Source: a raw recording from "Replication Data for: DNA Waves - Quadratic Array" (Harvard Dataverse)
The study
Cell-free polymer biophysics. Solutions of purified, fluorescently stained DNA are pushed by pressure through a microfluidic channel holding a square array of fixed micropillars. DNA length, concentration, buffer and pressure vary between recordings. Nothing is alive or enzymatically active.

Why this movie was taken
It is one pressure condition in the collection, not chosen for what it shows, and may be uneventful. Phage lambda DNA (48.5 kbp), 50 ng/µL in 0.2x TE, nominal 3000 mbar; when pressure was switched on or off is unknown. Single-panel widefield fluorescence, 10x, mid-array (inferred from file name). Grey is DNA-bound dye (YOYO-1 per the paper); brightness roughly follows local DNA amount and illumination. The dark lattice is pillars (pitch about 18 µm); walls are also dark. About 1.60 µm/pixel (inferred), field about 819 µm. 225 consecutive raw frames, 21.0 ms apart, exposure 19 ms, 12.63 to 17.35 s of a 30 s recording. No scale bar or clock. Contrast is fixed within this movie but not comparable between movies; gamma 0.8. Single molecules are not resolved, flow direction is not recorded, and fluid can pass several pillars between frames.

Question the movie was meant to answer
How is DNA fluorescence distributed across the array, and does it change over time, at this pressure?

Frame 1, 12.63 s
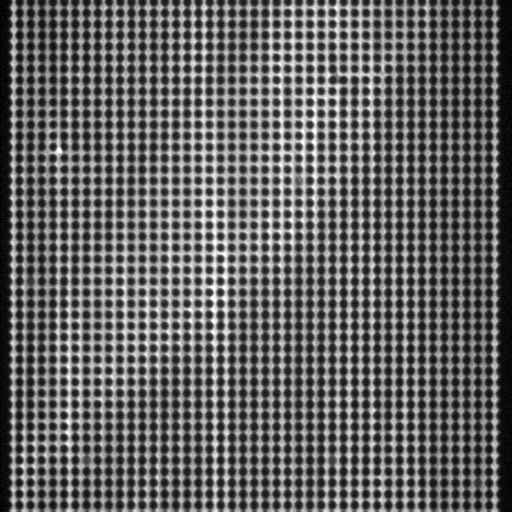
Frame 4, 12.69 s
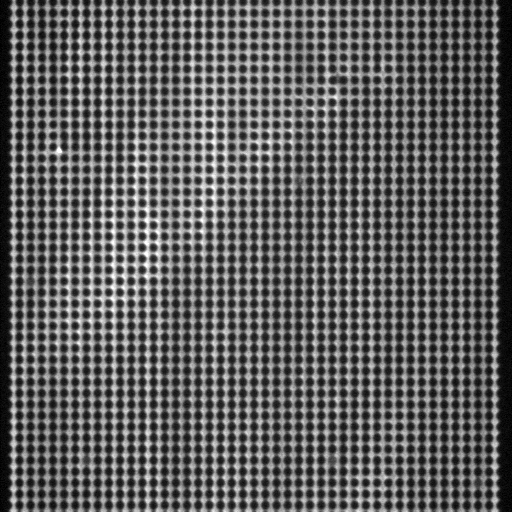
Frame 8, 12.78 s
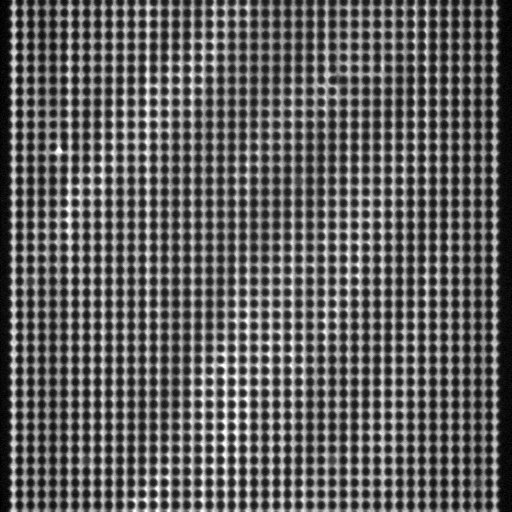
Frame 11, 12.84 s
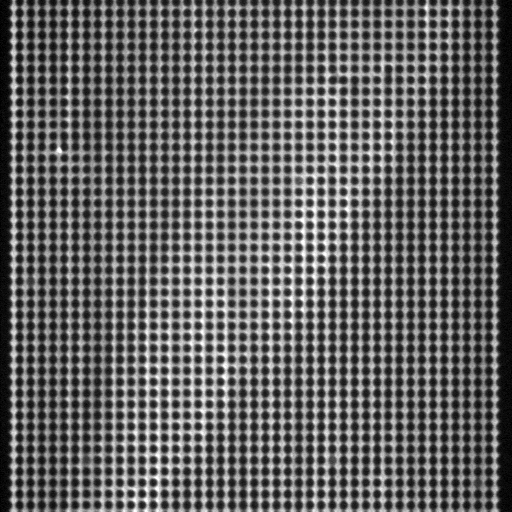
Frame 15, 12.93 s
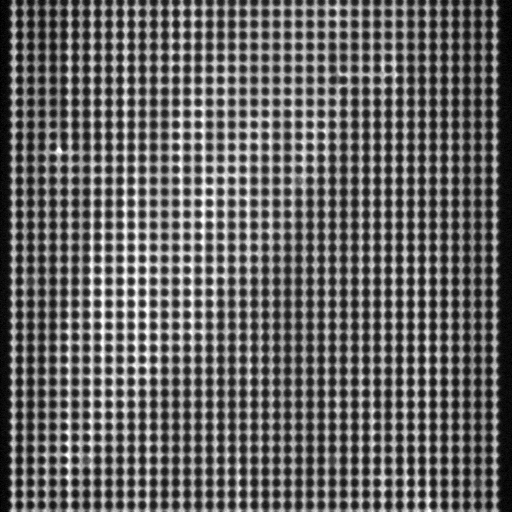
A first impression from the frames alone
Sustained, noisy train of oblique DNA waves that returns about every 0.3 s and moves far slower than the DNA in the lanes. Seen: zones in which DNA fills the gaps between successive pillars cross the array again and again, with the same tilt and direction. They neither damp nor lock in place over 4.7 s. Large waves return 0.23 to 0.36 s apart. Rear edges move about three rows per frame, while brightness within lanes crosses about 25 to 30 rows per frame in the same direction. Inference: the wave is a collective switching state that fluid passes through, not a parcel of DNA being carried. Flow should cross the field in one or two frames, so a 0.3 s rhythm needs a slow variable such as chain relaxation, pore-to-pore coupling or a modulated upstream supply. Elastic instability of polymer solutions in pillar arrays is established; that it drives this rhythm is not shown.

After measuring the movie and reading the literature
DNA waves travel slower than the flow
When DNA solution is pushed through a forest of tiny pillars, slanted bright waves roll through again and again at about one-seventh to one-ninth of the speed of the DNA streaks between the pillars, and the rhythm quickens as the pressure rises.

The pillars divide the channel into fast lanes along the flow and sheltered gaps between successive pillars. I fitted the lattice and followed gap and lane brightness separately.

What could not be tested comes first: there is no pressure log, polymer-free control, bead velocity or orientation signal, so elastic origin is taken from print.

The observation is real. At 3000 mbar the gaps fill and empty every 0.294 s, in 20 of 20 regions, with event intervals of 0.27-0.34 s. The wave is tilted, coherent across the array and undamped over 4.7 s. It moves along a column at 3 to 4.8 rows per frame depending on the estimator, against 27.6 (25.4-31.3) for lane streaks moving the same way. The first reader's numbers hold, with wave speed at the low end.

Two companion movies, of two opened, show the same waves, slower and weaker. Period lengthens to 0.525 s at 2000 mbar (20 of 20 regions near the median) and 0.619 s at 1500 mbar (16 of 20). Lane speed scales with pressure; wave speed rises somewhat faster, so the ratio is not fixed: 0.117, 0.136 and 0.149 with increasing pressure. A pump with one frequency, or a relaxation clock alone, would not do this.

Is the wave a state that fluid passes through? Partly. In three of three movies, streak brightness on one side of a wave matches the other side 12 to 16 rows on, one frame later, far faster than the wave. Over longer distances the match collapses inside waves but not outside them. So lane flow is slowed, deflected or mixed by the wave, which fits the published account in which flow switches obliquely and gap vortices grow and shed. That mechanism is not resolved at 10x.

The phenomenon is not new. The dataset was deposited to document elastic DNA waves. The source paper could not be opened; the nearest opened paper, PMC10893274, attributes the waves to it, reports frequency rising with flow rate and plots kymographs rescaled by flow velocity. Rising peak frequency with Wi is also known between two obstacles. What remains is a number, the wave-to-lane speed ratio, from three recordings of one field.

Could the data handling have produced it? Projection through the depth mixes fast and slow layers and may bias both speeds. The 19 ms exposure smears streaks, tested with synthetic streaks. The 4.7 s excerpt holds about 16 cycles at 3000 mbar and about 8 at 1500. The field holds about one wavelength, so apparent wavelength is unreliable. None of these creates a pressure-dependent moving front.

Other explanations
1. Fixed-frequency pump or regulator pulsation (about 3%). Predicts one frequency and in-phase modulation. Seen: frequency follows pressure, phase runs diagonally, whole-field modulation 0.042 against 0.138 locally. Pressure log not available.

2. Modulated upstream supply carried as a parcel (about 7%). Predicts travel at lane speed. Seen: about one-seventh to one-ninth. Slow transport by exchange with stagnant gaps would need roughly six to seven times more DNA in gaps than lanes; gaps are dimmer (75 against 118). That budget is inference, since projected brightness is uncalibrated. Loss of streak identity across waves means some exchange is likely, so a mixed version is not excluded. Waves entering from upstream are likely in any case (published start about 50 rows in).

3. Clock set by DNA relaxation alone (about 7%). Predicts a pressure-independent period; contradicted across three pressures.

4. Frame-rate aliasing or artefact (under 3%). A wave crossing a further wavelength per frame would be blurred out by the 19 ms exposure, and an aliased speed would not track pressure. The front moves smoothly through successive frames.

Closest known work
Nearest: PMC10893274 (opened, same group, 2024). Same: lambda DNA in a square pillar array of near-identical size, device-scale regular waves, gap vortex growth and shedding, left/right switching, frequency rising with flow rate (text, Fig. 5). Fig. 2 caption: kymographs scaled so that flow velocity x time is equal. Fig. 3 caption: narrow cone of wave directions. Differs: 400 ug/mL in 5x TE at 2x magnification. Left as new: only the measured wave-to-lane speed ratio and its rise with pressure, not found in the passages read.

PMC10603618 (opened). Same: waves, wake filling, about 1 Hz peak in one flow direction. Differs: triangular pillars.

PMC6368571 (opened in passages). Elastic waves between two obstacles; peak frequency grows linearly with Wi; cited simulations give wave speeds near half the flow speed or close to it. Differs: dilute polymer, velocity waves, two obstacles.

PMC9611613 (opened in passages). Pulsing DNA streams at high speed in DLD arrays.

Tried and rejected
My first draft said the wave-to-lane ratio was nearly constant at one-eighth. It mixed two estimators; with one estimator and a bootstrap the ratio rises from 0.117 to 0.149, so that claim is withdrawn. Lag-1 lane correlation (-20 / -15 / -12 rows) is biased low by exposure blur; short-spacing cross-spectral delays are biased high (synthetic controls), so only long spacings are used. The in-wave correlation at 3000 mbar was a plateau and did not show passage; the across-wave test replaced it. ACF maxima within thirds of the 3000 mbar movie landed on multiples of the period (0.63, 0.86 s) and were not used. The bootstrapped spectral peak at 1500 mbar is unstable. Wavelength of 28-33 rows is limited by field size. The full 30 s recording was not available.

